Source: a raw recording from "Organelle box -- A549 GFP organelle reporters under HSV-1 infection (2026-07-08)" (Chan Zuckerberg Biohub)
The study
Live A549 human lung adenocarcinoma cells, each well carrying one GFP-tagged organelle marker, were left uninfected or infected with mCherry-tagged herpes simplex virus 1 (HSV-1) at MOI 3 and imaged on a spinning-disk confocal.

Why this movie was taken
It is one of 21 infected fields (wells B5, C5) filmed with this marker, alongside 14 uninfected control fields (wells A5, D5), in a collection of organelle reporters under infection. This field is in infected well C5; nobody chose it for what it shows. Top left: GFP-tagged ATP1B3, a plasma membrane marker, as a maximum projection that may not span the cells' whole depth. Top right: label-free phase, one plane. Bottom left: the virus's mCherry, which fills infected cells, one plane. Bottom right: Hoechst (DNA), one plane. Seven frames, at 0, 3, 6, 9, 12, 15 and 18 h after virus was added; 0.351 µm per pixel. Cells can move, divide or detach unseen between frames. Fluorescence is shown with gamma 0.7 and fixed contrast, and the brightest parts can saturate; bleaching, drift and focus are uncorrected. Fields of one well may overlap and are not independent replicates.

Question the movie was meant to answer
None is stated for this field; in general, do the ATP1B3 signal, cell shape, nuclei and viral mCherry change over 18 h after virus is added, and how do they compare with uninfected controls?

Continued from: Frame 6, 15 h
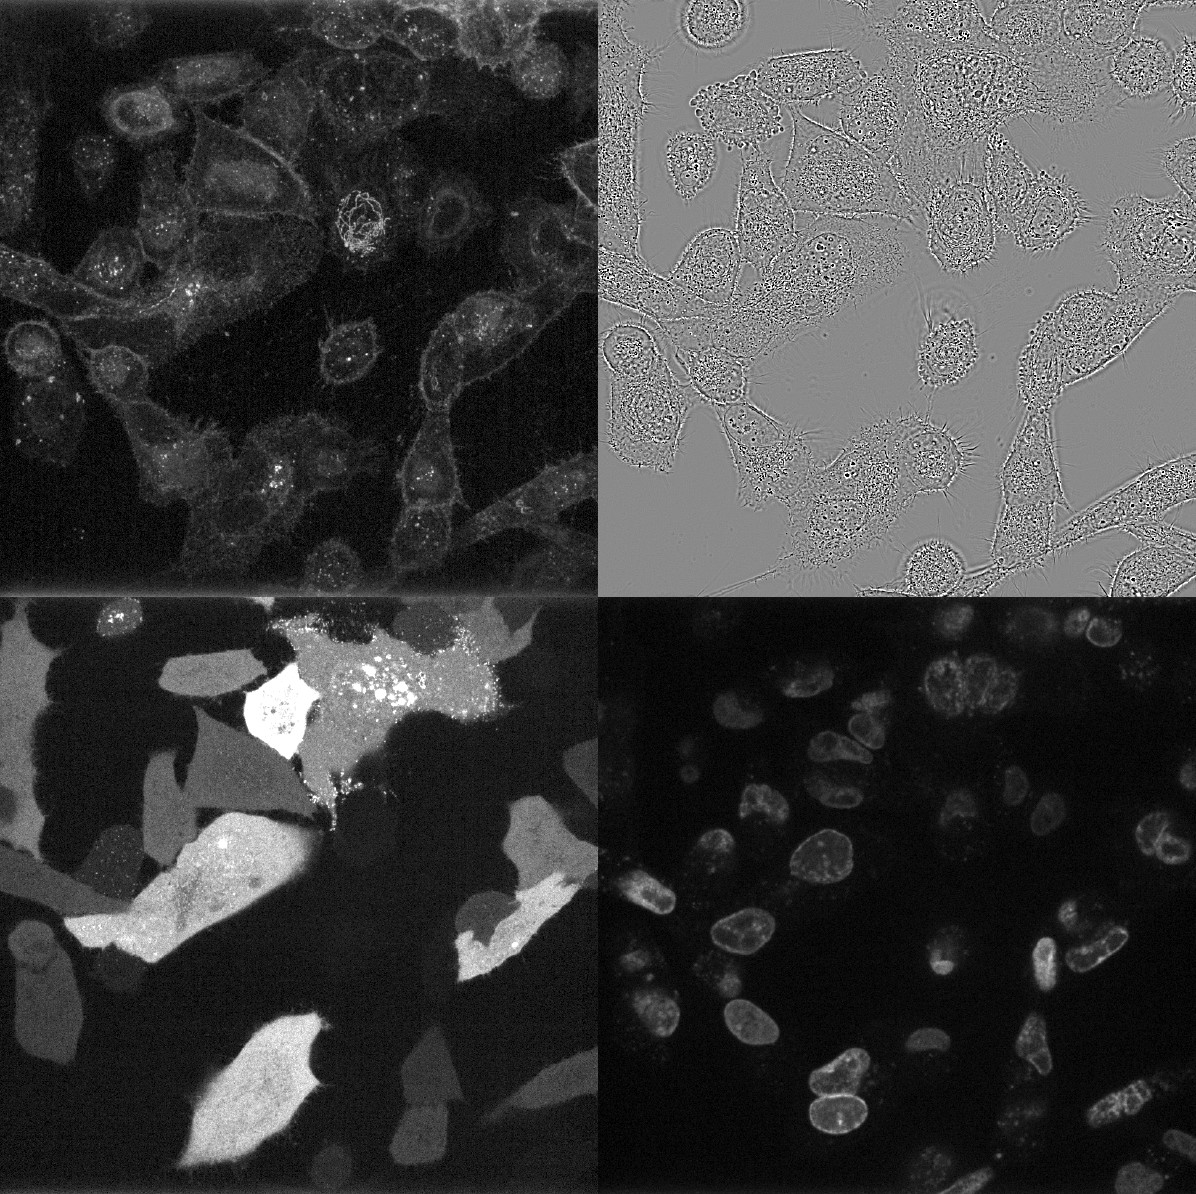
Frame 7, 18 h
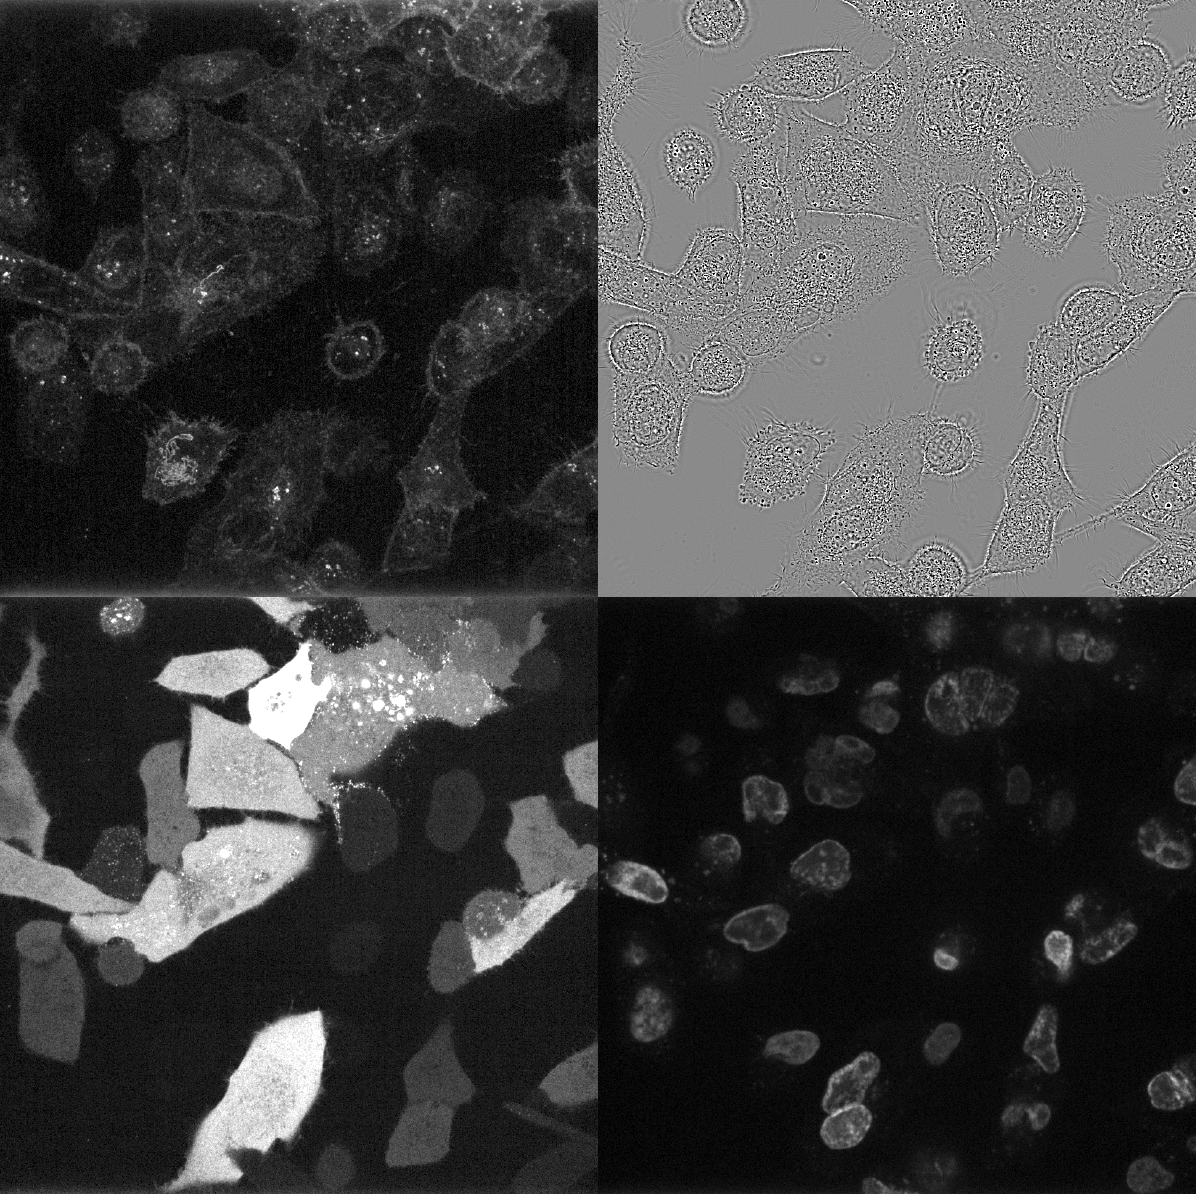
Viral gene expression is still deepening and reaching additional cells. mCherry has risen sharply in the triangular cell and in several moderate cells. Of two cells below the upper fused body, the nearer one, barely positive at 15 h, has strengthened and the other has become weakly positive. mCherry puncta now line the edge of the nearer one and still speckle the reporter-dark neighbour above, so virus or tagged cargo is probably reaching adjacent cells. Slow primary infections could also explain the new positives.

In the elongated body, a notch and darker seam lie between the two lobes. The seam does not argue against fusion: this zone has been darker since 9 h, it coincides with a cluster of ATP1B3 puncta and tubules between the nuclei, probably organelles excluding the reporter, and both lobes keep the same mCherry level. The persistent nuclear cluster likewise supports a multinucleate upper body.

The curled ATP1B3 ridges have given way to puncta in the weakly positive central cell, while similar ridges have appeared in a newly isolated, mCherry-negative cell at the lower left. This folding is therefore probably transient and linked to shape change more than reporter level. The large left-edge cell has retracted, leaving fibres. ATP1B3 persists on edges and puncta, but its perinuclear level is about a quarter of the start, against 73–83% in uninfected fields. If imaging was the same, bleaching cannot explain most of this loss.

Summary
HSV-1 turned a spread A549 layer into a patchwork of separated cells at different stages of viral gene expression. At 0–3 h the cells crawled and remodelled their contacts, ATP1B3 marked edges and internal pools, and mCherry stayed at background. By 6 h two cells were weakly positive, while many reporter-dark neighbours had already narrowed or rounded. At 9 h several cells expressed mCherry, a multinucleate body carried bright puncta, and ATP1B3 had fallen to a little over half its starting level in dark and positive cells alike. By 12–15 h expression had deepened and reached many more cells, some with Hoechst concentrated at nuclear rims. At 18 h about nine in ten nuclei lay in positive cells, at very different levels.

These steps fit known HSV-1 biology: viral genes are expressed, replication compartments probably push host chromatin outward (PMC6832731), and many host proteins decline, most of all late in infection (PMC7539533); whether ATP1B3 is among them was not established here. ATP1B3 persisted on edges, threads and puncta. Some rounded cells respread while positive, so the change was not uniform collapse.

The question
Yes, with limits: four other uninfected and infected features can be compared, using three uninfected fields (wells A5, D5) and two more infected ones (B5, C5). mCherry rises from none at 0–3 h to two cells at 6 h and most cells by 18 h; uninfected cells stay at background. Cell shape changes: the layer's ATP1B3-covered area falls from about 93% to 58%, partly because dim edges drop out, but gaps are plain in phase. Uninfected layers closed their gaps to 92–100%, with dividing cells in two of the fields. Perinuclear ATP1B3 falls to about 27% of its start in all three infected fields, against 73–83% in uninfected ones, so bleaching under the same imaging explains only a minor part. Flattening, reduced synthesis and removal are not separated. Nuclei with rim-concentrated Hoechst reach about 39% at 12 h, against 11–15% uninfected; by 18 h this measure no longer separates the groups, and one plane and uneven focus limit it. Retraction and ATP1B3 loss are thus associated with virus addition, but both occur in cells without detectable mCherry, so hidden infection and signals from neighbours remain possible.

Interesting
1. ATP1B3 forms curled ridges in weakly positive or dark cells: one central cell at 15 h, another at lower left at 18 h. Similar ridges occur in another infected field and were not evident in the three uninfected ones. They could be surface folds made as a cell contracts, or tubular internal membrane. The structures are clear, their identity uncertain. Z-stacks with an impermeant surface dye, plus blinded scoring of all controls, would distinguish these.

2. mCherry puncta spread from the upper multinucleate body to its edges and over neighbours (12–18 h). This could be virus or tagged cargo moving between cells. I am moderately sure of the spread, not of transfer or infectivity. Capsid staining, neutralising antibody added after entry and faster imaging would test it.

3. Multinucleate positive bodies suggest fusion. In the upper body two of three nuclei were already paired at 0 h, so only the third is new. In the elongated body two separate cells became one with equal mCherry in both lobes; the dark seam was present from 9 h and coincides with an ATP1B3 cluster. Confidence is moderate. Mixing two cytoplasmic labels, with and without blocking viral gB, would test it.

